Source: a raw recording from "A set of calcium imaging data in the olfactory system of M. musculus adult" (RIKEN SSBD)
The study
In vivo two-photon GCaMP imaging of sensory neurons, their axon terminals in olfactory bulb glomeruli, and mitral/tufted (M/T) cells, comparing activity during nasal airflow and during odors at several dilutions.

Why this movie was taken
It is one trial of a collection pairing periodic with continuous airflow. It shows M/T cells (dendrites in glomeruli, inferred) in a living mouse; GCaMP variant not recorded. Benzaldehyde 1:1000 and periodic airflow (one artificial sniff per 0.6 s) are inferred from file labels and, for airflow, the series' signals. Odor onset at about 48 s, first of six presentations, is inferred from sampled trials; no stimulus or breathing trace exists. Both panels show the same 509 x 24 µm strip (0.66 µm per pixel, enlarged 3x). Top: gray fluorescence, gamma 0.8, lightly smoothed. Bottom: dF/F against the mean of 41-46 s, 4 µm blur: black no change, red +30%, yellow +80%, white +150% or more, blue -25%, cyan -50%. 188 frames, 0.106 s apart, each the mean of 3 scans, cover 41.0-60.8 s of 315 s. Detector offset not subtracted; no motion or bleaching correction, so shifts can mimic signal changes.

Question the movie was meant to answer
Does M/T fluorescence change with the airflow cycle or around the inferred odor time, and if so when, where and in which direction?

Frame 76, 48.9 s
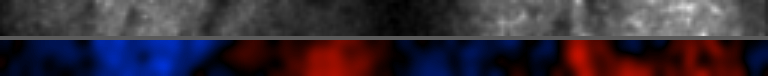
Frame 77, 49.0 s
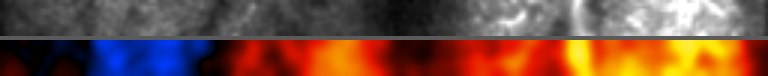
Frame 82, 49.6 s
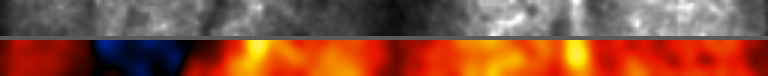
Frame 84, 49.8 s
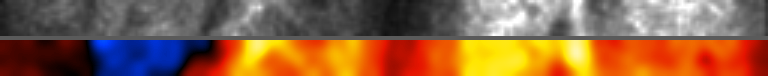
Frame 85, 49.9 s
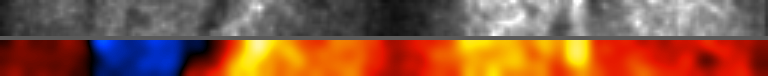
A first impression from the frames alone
The dim territory contains two functional domains, a transient one nearest the gap and a sustained one beside the tuft, with no clear border in raw fluorescence. Seen: at 48.9 s the rise is strongest in the half nearest the gap, while the half beside the tuft barely changes. By 49.5-50.0 s both are strongly excited. By 50.5 s the gapward half is at or slightly below baseline, while the other half is still near its maximum, with a sharp functional edge that is still in place at 51.2 s. The gray image shows only a smooth dimming there. Inference: two glomeruli, or dendrites of two M/T groups, lie side by side; the first to respond is also the first to stop. The notes mention different slopes on the two sides but treat the sustained bursts as one dendritic region.

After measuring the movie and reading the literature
One dim patch holds two different odor responses
In two of two trials from one strip of mouse olfactory bulb, a dim stretch that looks continuous contains two neighbouring, partly overlapping signals: one responds to the odor first and stops after about a second, while the other rises later and lasts about twice as long.

Not testable here: anatomy, depth, the other five presentations, other odors and other animals. What follows rests on 2 of 2 trials over the same strip.

The dim stretch between the tuft and the dark gap looks like one region in raw fluorescence but carries two odor responses. With periodic airflow the gap side lights first: in frame 76 it is up 63%, while the tuft side is up 8%, barely above noise. Half-rise is 48.97 s against 49.23 s. The gap side has half-fallen by 50.02 s, the tuft side only by 51.44 s. By frames 91-97 the gap side is at baseline and the tuft side still strongly raised. Continuous airflow gives the same order.

The border returns at native column 102 in both trials, with a fitted width of 16-19 µm. Unmixing shows that the two signals overlap over some 25-30 µm, so the edge is less sharp than it looks; a step fits held-out rows better than a straight line but no better than a cubic curve. Two components nevertheless account for over 99% of the power.

Outside the odor response, the two sides fluctuate largely separately. Within-side correlation exceeds cross-border correlation, with an interval excluding zero, in 7 of 8 tests; the eighth is inconclusive. The correlation minimum does not sit exactly at the odor border. A difference in sniff phase, attractive at first, did not survive testing for the tuft side as a whole.

Motion, saturation and repeated frames do not explain this. Blur and scan averaging can broaden an edge but cannot make two time courses.

The best inference is two neighbouring glomerular M/T territories that overlap in the optical section (about 0.65). Their sizes are compatible with published glomeruli. The main rival is that the gap-side signal is out of focus or diffuse: it fades smoothly, and its odor time course is 93-99% explained by a distant strip. Against that, it keeps private fluctuations after distant regions are regressed out and has a local peak at onset. Sister-cell compartments within one glomerulus remain possible.

That the first to respond is the first to stop holds for this pair in 2 of 2 trials. Across six hand-chosen regions it is only suggestive, and the left end patch in the continuous trial goes against it. Its cause is untested.

The nearest paper opened, PMC8059884, already reports glomeruli that differ in onset and duration for one odorant. Only this local pair is new. The source paper could not be read, so whether it plots these regions is unknown.

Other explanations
1. T is out-of-focus or diffuse signal beside, and partly over, one in-focus glomerulus S; about 0.2. For: smooth fading, broad crossfade, time course shared with the strip at x 190-196. Against: local peak at x 108-115 in frame 76 and private fluctuations.
2. One glomerulus with sister M/T groups of different duration; about 0.1. For: published sister-cell diversity. Against: near-zero cross-border correlation before and after odor, except that it is 0.25-0.31 at some positions in the continuous trial before odor.
3. Smooth gradient of duration; about 0.04. For: a cubic curve fits as well as a step, and onset is graded within S. Against: a straight line fits worse, and columns are described by two templates.
4. Motion, focus or display artefact; about 0.01. Against: shifts of 0.7 native pixel or less, repeat in 2 of 2 trials.

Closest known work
Nearest: PMC8059884 (passages opened). Glomeruli activated by one odorant differ in onset, rise and duration of glutamate input to M/T dendrites, and sustained or adapting patterns match M/T calcium. Same kind of diversity; left as new is only this local pair.
PMC6597857 (passages opened): M/T latency and duration vary even among sister tufted cells; supports rival 2.
PMC12236928 (passages opened): early glomeruli drive their M/T cells while late ones are filtered, on a within-sniff scale; it also segments glomeruli by functional SVD.
PMC5890244 (passages opened): diverse sister M/T responses.
PMC6397951 (passages opened; abstract): glomerulus-specific onset latencies in juxtaglomerular cells.
PMC12686850 (passages opened): glomerular size and shape.
PMC3610170 (passages opened): two-photon M/T glomerular signals are spatially confined.
PMC6768483 (passages opened): no matching border in the passages read.

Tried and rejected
- Opposite sniff phase as evidence: withdrawn for S as a whole. S has no peak at the sniff rate (peak 1.05 Hz; 5.7% of frequencies stronger; phase interval about 150 deg wide). Only its near edge, x 76-84, is rhythmic (172 deg); T is (7 deg). The continuous trial has no sniff rhythm in S or T to test.
- Truly sharp border: narrowed to a 25-30 µm crossfade.
- Straight-line gradient: fits worse; a curved gradient is not excluded by fit alone.
- Undershoot of T: +0.06 in main, -0.08 (about 2 SD) in continuous; not established.
- NMF: the transient component spreads into S, consistent with the overlap.
- Motion, saturation (0.06%) and repeated frames: do not explain it.
- Low cross-correlation is not unique to the border: in the continuous trial it is also 0.14-0.24 in the dark gap at x 122-128, where signal is weak.
- Averaging and excerpting: three-scan means, up to 4 µm blur and row averaging can widen an edge and raise nearby correlations, but cannot create two time courses. The excerpt holds one of six presentations.

